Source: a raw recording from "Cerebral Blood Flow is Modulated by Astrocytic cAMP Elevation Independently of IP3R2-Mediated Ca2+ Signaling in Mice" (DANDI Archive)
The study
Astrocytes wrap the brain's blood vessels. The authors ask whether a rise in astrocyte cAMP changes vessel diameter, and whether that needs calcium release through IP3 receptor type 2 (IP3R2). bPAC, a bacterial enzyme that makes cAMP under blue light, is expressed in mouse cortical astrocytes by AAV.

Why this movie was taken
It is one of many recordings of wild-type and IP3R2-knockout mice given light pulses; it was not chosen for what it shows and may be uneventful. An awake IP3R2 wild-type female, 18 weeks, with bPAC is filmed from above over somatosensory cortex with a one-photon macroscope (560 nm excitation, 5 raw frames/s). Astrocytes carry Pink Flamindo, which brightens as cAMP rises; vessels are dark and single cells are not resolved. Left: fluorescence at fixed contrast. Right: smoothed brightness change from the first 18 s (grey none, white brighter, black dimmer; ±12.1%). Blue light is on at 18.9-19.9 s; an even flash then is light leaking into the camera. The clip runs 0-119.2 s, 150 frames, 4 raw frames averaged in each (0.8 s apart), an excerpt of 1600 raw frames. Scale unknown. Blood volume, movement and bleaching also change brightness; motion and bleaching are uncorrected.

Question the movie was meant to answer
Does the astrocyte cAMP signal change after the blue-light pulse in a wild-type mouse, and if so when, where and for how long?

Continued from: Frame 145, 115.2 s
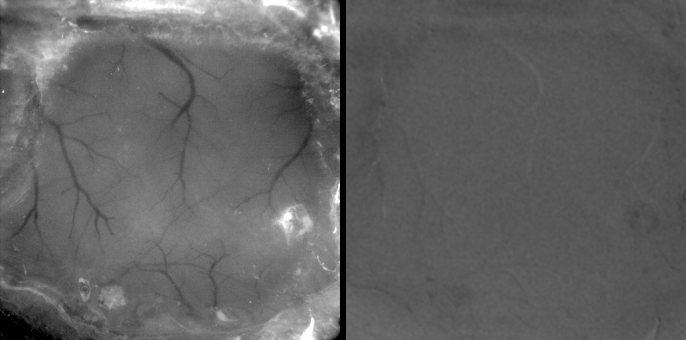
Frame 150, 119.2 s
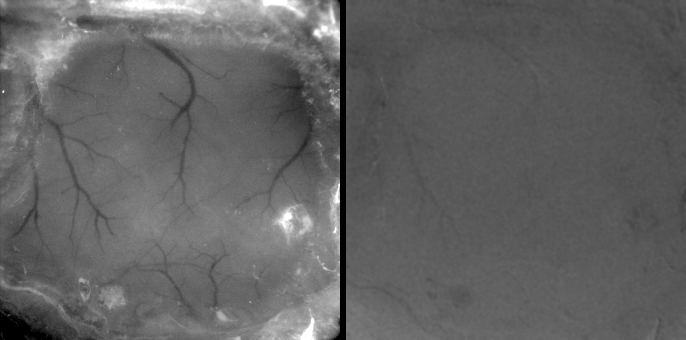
The astrocytes finish the recording near resting cAMP, about 99 s after the light. Pink Flamindo lies nearly 4% below its starting level, but the margins do too, and the lower-central islands have not returned, so the drift is not specific to astrocyte signalling.

The pial vessels run through one more reversal. The large upper vessel and lateral trunks are dark by 116.0 s. The outermost lateral vessel brightens at 116.8 s, the neighbouring trunk and upper vessel follow at 117.6 s, and by 119.2 s both are faintly dark again. A swing of about 3 s is fast for spontaneous vasomotion, typically near 0.1 Hz in awake mice, so small movements or arousal-linked blood-volume changes are likelier.

Overall, the light was followed by one probable cAMP rise, strongest in lower-central cortex: it climbed to a plateau within about 3-4 s of light-off, held there for more than 10 s and faded by about a minute after the light. Vessels fluctuated throughout, thin branches often darkening as the trunks brightened, before the light as well as after it, so this recording alone establishes neither a cAMP-driven diameter change nor any role for IP3R2.

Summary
Cortical astrocytes normally make cAMP when neuromodulators act on their receptors; here light-activated bPAC makes it directly and phosphodiesterases remove it. Pink Flamindo stays near baseline until 17.6 s, and light leak masks the pulse. By 20.8 s a soft-edged parenchymal patch in lower-central cortex remains about 8% bright. It grows in the dark to a plateau near 12% by about 23 s, holds until the mid-30s, then fades; it is still about 5% up at 55.2 s and indistinguishable by 86.4-91.2 s. Upper cortex rises by about half as much and fades somewhat faster. The likely sequence is lingering bPAC activity outpacing phosphodiesterases, then relaxing while they clear the product. The patch stays in place, favouring local production over a travelling wave. Pial vessels brighten and darken within seconds before, during and after this rise, probably through arousal, blood volume or movement. By 119.2 s no second rise has appeared, and cortex and margins alike have drifted nearly 4% below their starting level.

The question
Partly. Astrocyte Pink Flamindo does change after the pulse: it is raised when the light ends, grows by 21.6-22.4 s, plateaus from about 3 s to about 15 s after light-off and lasts roughly 60-65 s, strongest in lower-central cortex and weaker elsewhere in the window. The flat field to 17.6 s and the frames at 20.8, 22.4, 37.6, 55.2 and 91.2 s show this. Growth in darkness argues against light leak or simple photoactivation, and in cultured cells carrying Pink Flamindo without bPAC blue light caused little rise (PMC5544736). A second recording of the same mouse repeats the patch, its plateau and its time course, and a recording from a knockout mouse also shows a long rise after the pulse. There is still no bPAC-free control in mouse cortex, so cAMP is probable rather than proven. Onset is hidden by leak, and drift blurs the end. This movie cannot test vessel diameter reliably or any need for IP3R2.

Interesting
First, small islands within the patch keep their positions as it fades (55.2 s, still faint near 80 s), and nearly the same pattern returns in the second recording of this mouse. Groups of astrocytes may differ lastingly in bPAC, sensor or phosphodiesterase activity. I am confident they are fixed, but unsure why. Expression maps, two-photon imaging and phosphodiesterase inhibitors would separate these.

Second, a thin diagonal branch and an arching one darken while the large trunks are bright at 12.8-14.4, 71.2 and 113.6-114.4 s; the diagonal branch also darkens as the upper vessel is bright at 20.8 and 38.4 s. Both thin branches darken alone at 67.2 s and brighten at 88.0 and 92.0-93.6 s. They may be small arteries dilating and constricting with arousal over veins that briefly hold less blood; confidence is moderate, because movement often accompanies the trunk changes. Since the pattern precedes the light, it needs no cAMP pulse. Labelled plasma, line scans of diameter and pupil or movement tracking would test this.

Third, upper cortex looks back at baseline near 50 s, but much of that is shared drift: against the upper margin it still keeps roughly half of its early rise and reaches rest by about 70 s. Even so it halves several seconds before the patch, here and in the second recording. A smaller cAMP load may be cleared sooner, or bPAC may stay active longer where the dose is greater; I have low confidence in either. Varying the light dose, with a cAMP-insensitive sensor to correct for drift, would decide.

